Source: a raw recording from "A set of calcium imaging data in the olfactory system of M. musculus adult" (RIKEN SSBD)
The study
In vivo two-photon GCaMP imaging at several stages of the olfactory pathway (sensory neuron cell bodies, their axon terminals in glomeruli, mitral/tufted cells), comparing activity under different nasal airflows and at several odor dilutions.

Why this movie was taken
It is one of a series pairing periodic with continuous airflow; a continuous-airflow counterpart at the same dilution is listed. This is the periodic one: amyl acetate 1:100000, one artificial sniff per 0.6 s (odor, dilution and airflow inferred from file labels, the sniff period also from the series' signals). Signal is from mitral/tufted cells, probably dendrites in glomeruli (inferred); GCaMP variant not recorded. Both panels show the same 509 x 24 µm strip. Top: fluorescence in gray, lightly smoothed. Bottom: dF/F against the mean of 41-46 s, blurred by 4 µm: black no change, red +30%, yellow +80%, white +150% or more, blue -25%, cyan -50%. 188 frames, 0.106 s apart, each the mean of 3 scans, cover 41.0-60.8 s of a 315 s recording. Odor onset, the first of six presentations, is inferred at about 48 s; no stimulus or breathing trace exists. Motion, bleaching and detector offset are uncorrected.

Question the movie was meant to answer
Does mitral/tufted cell fluorescence change during pulsed airflow and this odor dilution, and if so where and when?

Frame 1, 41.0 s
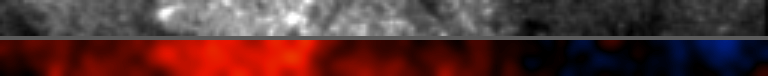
Mitral and tufted cells are the olfactory bulb's output neurons. Each normally sends one apical dendrite into a single glomerulus, where axons of sensory neurons sharing one odorant receptor excite it. Periglomerular and short-axon cells shape that input, and granule cells inhibit the lateral dendrites deeper down. GCaMP brightens as calcium enters active dendrites, so it reports spiking and synaptic drive with a lag. Known work shows that many sensory neurons also respond to airflow pressure, so each sniff can drive the bulb without odor. Here air is pulsed every 0.6 s, and dilute amyl acetate should arrive near 48 s; the test is whether odor adds to, reshapes or suppresses this rhythm, and in which glomeruli.

The bulb is already active before odor. One stretch of neuropil about 100 µm wide, the size of a glomerulus, sits roughly 30-40% above its own 41-46 s average, while its neighbours are only slightly raised and the dim far end is slightly below average. The sharp borders suggest that dendrites sharing one glomerulus are rising together, probably with an air pulse. A single frame cannot separate that from spontaneous bursting, and uncorrected motion or bleaching could explain the weaker differences.

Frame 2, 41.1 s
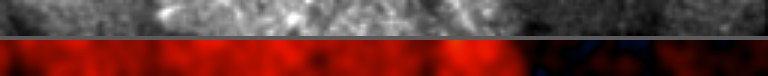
The rise has now recruited most of the strip, so the glomeruli probably fire at different phases of one air-pulse cycle. The stretch that led a frame ago slips slightly, to about +23%, as if just past its peak. The neuropil on either side catches up to about +20%. The largest jump is in a patch roughly 55 µm wide beside the dim zone, from about +7% to +25% within 0.1 s. Its bright processes stay in place, which argues against sideways motion, though a shift in depth remains possible.

Such staggering is known in the bulb: sensory input reaches glomeruli with different latencies, and tufted cells tend to fire earlier in the sniff than mitral cells. Which applies here cannot be told. The dim zone stays near baseline behind a sharp border, so its dendrites get little drive or are held back by inhibition. The far end climbs from below average to slightly above it. One rise does not yet establish a 0.6 s rhythm.

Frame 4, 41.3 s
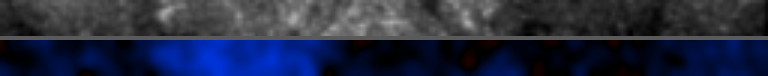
The glomerular dendrites now shed the calcium from this burst, largely in the order they gained it. The stretch that led the rise falls first, near its average by 41.2 s and about 20% below it by 41.3 s. The patch beside the dim zone still holds about +20-25% at 41.2 s, then drops to near average, as does the neuropil between them. The delay on both rise and fall supports a phase difference between glomeruli.

The drive has probably ended, leaving pumps and exchangers to clear calcium, perhaps helped by periglomerular inhibition. A drop this fast suggests brief firing and a quick indicator. Below average need not mean suppression: the reference includes the peaks, so a trough between bursts should fall below it. The dim zone barely changes, and bright processes stay in register, making uniform movement less likely, though depth shifts could add to the fall. The next rise will test the 0.6 s rhythm.

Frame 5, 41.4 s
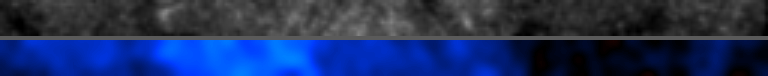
The mitral and tufted dendrites beside the leading stretch now lose calcium in turn, while that stretch slows as it nears its trough. It moves from about -20% to -30% or slightly lower, a smaller step than the previous two, as expected when firing has stopped and clearance acts on a shrinking excess. Its neighbours, including the patch beside the dim zone, drop from near average to about -15 to -20%, so they still trail by roughly one frame. This supports the phase difference between glomeruli.

From peak to trough, the leading stretch has lost about half its fluorescence within 0.4 s, so the drive before odor is substantial. The dim zone stays near its average while its neighbour falls, arguing against a strip-wide loss of light, though uncorrected detector offset would mute changes there. Low sensory drive between air pulses is probably enough to explain the trough; local inhibition may deepen it, but the frames cannot show that.

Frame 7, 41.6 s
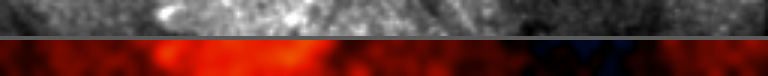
A second burst now drives the mitral and tufted dendrites, and the same glomerulus-sized stretch leads it. From about -30% at 41.4 s, this stretch reaches its average by 41.5 s and about +35-40% by 41.6 s, nearly doubling its fluorescence in 0.2 s. Its neighbours are still about 15-20% below average at 41.5 s, then jump to about +10-15% in one frame. The far end also rises, to about +15%, while the dim zone stays flat or dips slightly.

The return to nearly the 41.0 s pattern after 0.6 s matches the air-pulse period, which makes random bursting less likely. The probable cause is airflow-evoked sensory input, reaching or exciting the leading glomerulus sooner or more strongly. Its bright processes intensify in place, so sideways motion is a poor explanation, but pulse-locked movement in depth could share this rhythm. One repeat is suggestive; further cycles must show that it persists.

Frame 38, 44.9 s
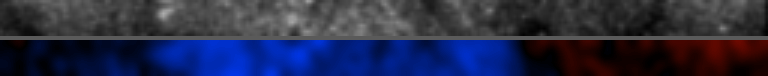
The mitral and tufted dendrites are still following the air pulses, with no sign of a lasting change before odor. About five periods after the 41.6 s burst, the same glomerulus-sized stretch leads again: it jumps from roughly 20% below average to almost +30% by 44.6 s, then falls to about -20% by 44.9 s. The current low is therefore the between-pulse phase, not new suppression, and the persistence makes airflow-evoked input the likeliest driver.

The neighbours keep less constant responses. The flank away from the dim zone peaks about 0.1 s late, while the far end, already raised with the leader at 41.6 s, now peaks near 44.8 s as the leader falls. Such opposite changes argue against uniform depth motion. The patch beside the dim zone barely reaches average in this cycle, although most earlier pulses took it to about +20-27%, probably because its input is weaker or local inhibition stronger this time. The dim zone remains nearly flat. Any odor effect must exceed this cycle-to-cycle variation.

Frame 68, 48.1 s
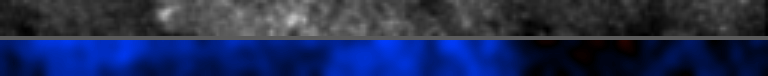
The mitral and tufted dendrites remain locked to the air pulses, with no clear odor response yet. The lead glomerulus-sized stretch swings between about +25% and -30% in the last full cycle, close to its earlier range. At 48.1 s it is already recovering from its trough, while the neuropil on both sides is still low, so it again starts first.

Timing elsewhere is less fixed than the earlier lag suggested: the patch beside the dim zone now rises with the leader and stays raised slightly longer, and at 47.0 s it reached about +37%, above the leader itself. The neuropil between them is still below average as both light up, and the far end peaks about 0.2-0.3 s later. These sharply bounded, different phases favour separate glomerular compartments over shared depth motion. The patch's stronger response probably reflects changing airflow drive or inhibition, since it began before the inferred odor onset. At 48.1 s, odor has had little time to reach the nose and drive calcium.

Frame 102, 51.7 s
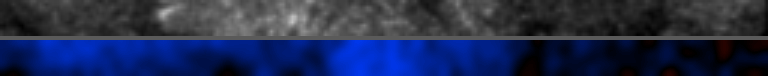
Amyl acetate has driven a strong, brief response that splits these compartments: two are excited, one loses its bursts, and the leader carries on. The flank's dendrites jump from about -12% to +52% in one frame at 48.7 s, reach +65%, fall almost to average by 49.2 s, then burst again to nearly +70% at 49.4 s; no earlier flank burst passed +20%. The far end follows a frame later, climbs to about +67% by 49.2 s and stays above +35% until 49.8 s. A third flank burst, at 50.0 s, reaches only +30%.

Meanwhile the neuropil between leader and patch misses two bursts. It stays below average from 48.7 to 49.9 s, sinking to -34%, deeper than any earlier trough, then bursts normally at 50.1 s. The leader still peaks near +30%, so the airflow drive persists and strip-wide motion is unlikely. The patch shows no clear change.

Sensory neurons feeding the flank and far end probably bind this odor well. The flank, usually just behind the leader, now rises with or ahead of it, as if odor made its input arrive earlier. Interneurons may silence the middle neuropil, but reduced sensory release is as likely: elsewhere, suppressed mitral/tufted calcium nearly always accompanied reduced glutamate input (PMC8059884).

The dim zone brightens along one edge at 48.2-48.5 s, up to +16% overall, before the main response; its cause is unclear. By 51.7 s only the airflow rhythm remains.

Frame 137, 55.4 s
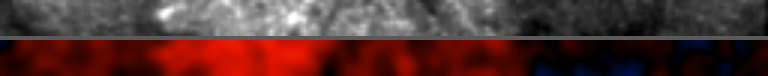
The mitral and tufted dendrites have settled back into the airflow rhythm, and the amyl acetate response does not recur in this interval. The flank bursts to only about +10-15% per pulse, the far end to +17% at most, and the neuropil silenced by odor again fires with each pulse, at about +10-24%. Both excitation and suppression were therefore short-lived, as expected once odor leaves the nose and the drive to these glomeruli ends.

The lead glomerulus-sized stretch completes another 0.6 s cycle: from about +25% at 54.8 s it reaches average by 55.0 s, bottoms near -30% at 55.2 s, then nearly doubles its fluorescence to regain its peak at 55.4 s. Its swing matches the pre-odor bursts, so its airflow-evoked sensory drive came through the odor intact. The flank's average sits about 4% lower than before odor; bleaching or mild after-suppression could explain that.

The neuropil between leader and patch, and the patch itself, again lag, still about +10% when the leader is back at average. The far end now rises only weakly and falls with the leader, probably because its airflow drive is weak or variable.

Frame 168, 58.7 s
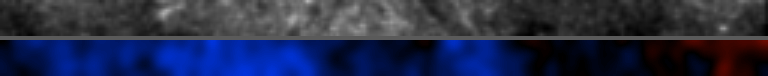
The mitral and tufted dendrites still burst once per air pulse, and no second odor response has appeared nearly 9 s after the first ended. The lead stretch falls to about -30% at 58.2 s, jumps to roughly +23% at 58.4 s, and is back near -20% by 58.7 s, a swing close to its range before odor.

This cycle separates the phases well. The patch beside the dim zone starts with the leader but peaks a frame later; the neuropil between them is still about 7% below average at the leader's peak and tops out at 58.5-58.6 s. The far end also peaks at 58.6 s and stays slightly raised while the leader falls, so it can still trail the leader. The neighbours' troughs, near -20%, match those of pre-odor cycles and are much shallower than the odor-time low of the neuropil between leader and patch, so no lasting inhibition is evident.

The compartments excited or suppressed by amyl acetate have thus returned to airflow-evoked input, with their stagger intact.

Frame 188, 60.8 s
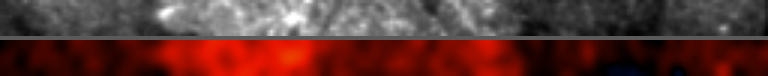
The mitral and tufted dendrites end the movie as they began, bursting once per air pulse, with the brief amyl acetate response long over. The lead stretch goes from about +25% at 60.2 s to -33% at 60.6 s, then roughly doubles its fluorescence to almost +30% by 60.8 s, matching pre-odor bursts. The patch beside the dim zone peaks a frame later at 60.3 s, and the neuropil between is still about -15% when the leader regains its average at 60.7 s. That neuropil, silenced during odor, bursts with every pulse again.

The far end is slightly below average at one leader peak and raised at the next, so its phase under airflow alone varies. Frames sampling each pulse at different phases may exaggerate this. Its weak airflow bursts contrast with its strong odor response, suggesting that the sensory neurons feeding it respond far better to amyl acetate than to air pressure.

Airflow-evoked sensory input, shaped by local inhibition, probably explains the rhythm. The remaining presentations, beyond this clip, would show whether the odor-time pattern of excitation and suppression repeats.

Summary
Mitral and tufted cells collect sensory input in glomeruli and send it out of the olfactory bulb, while local interneurons shape its timing. Here their dendrites, probably within glomeruli, burst every 0.6 s from 41.0 to 60.8 s. One glomerulus-sized stretch, about 100 µm wide, usually leads, swinging between about +25-33% (41.6 s) and -30% (41.4 s). Its neighbours swing less and trail it by about 0.05 s on average; the far end is weak and variable, trailing by about 0.1 s. The rhythm precedes odor and is absent in the continuous-airflow counterpart, so airflow-evoked sensory input is its probable source.

From 48.7 s amyl acetate adds a response lasting about 1-1.5 s. The flank away from the dim zone fires two large bursts, to +65-68% (48.8 and 49.4 s), then a smaller one at 50.0 s. The far end rises to +67% by 49.2 s and stays high until 49.8 s. The neuropil between leader and patch misses two bursts and sinks to -34% (49.3 s), while the leader continues unchanged. By 51.7 s only the airflow rhythm remains.

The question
Yes, in two ways. First, airflow pulses alone make most of the strip brighten and dim, strongest in the lead stretch; the dim zone takes little part. Second, 1:100000 amyl acetate changes activity between 48.7 and about 50 s: it excites the flank and far end to more than three times their largest pre-odor peaks, suppresses the neuropil between leader and patch, and leaves the leader and, as far as can be told, the patch alone. Continuous airflow gives excitation in the same two compartments at about the same time, so this is not an accident of pulsed flow. There the middle neuropil dips only weakly, to about -17%, with no airflow rhythm to lose.

Limits: odor onset is inferred from signals like these, so latency cannot be measured; only one presentation is shown; detector offset is not subtracted, so percentages are probably understated. The strip shows no sideways shift in step with the signal, but depth motion was not measured; opposite changes in neighbours make it an unlikely cause.

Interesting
1. The same odor excites two compartments and silences another that airflow was driving. Interneurons may inhibit it, or its sensory neurons may release less; other work found that suppressed mitral/tufted calcium nearly always accompanied reduced glutamate input (PMC8059884). I am confident of the suppression, not its cause. Imaging glutamate and calcium together, then silencing short-axon or periglomerular cells, would separate these.

2. The flank normally trails the leader slightly but rises with or ahead of it during odor (48.7 and 49.3-49.4 s). Odor may advance firing within each pulse, or a larger response may simply cross threshold sooner. Confidence is moderate, since frames are 0.1 s apart and only two bursts are involved. Faster scans with a recorded airflow trace would test it.

3. The flank fires in paired bursts about 0.6 s apart even under continuous airflow, while the far end stays raised between them in the pulsed movie. The odor itself may be pulsed, with the far end's input outlasting each pulse, or cells there may clear calcium more slowly. Confidence in the pattern is good, in its cause low. A measured odor trace and sensory-terminal imaging would help.

4. The dim zone brightens along one edge at 48.2-48.5 s, up to +16%, and nowhere else as strongly. This could be an early odor response or a spontaneous burst; it is not seen at that time under continuous airflow. Repeated presentations would decide.

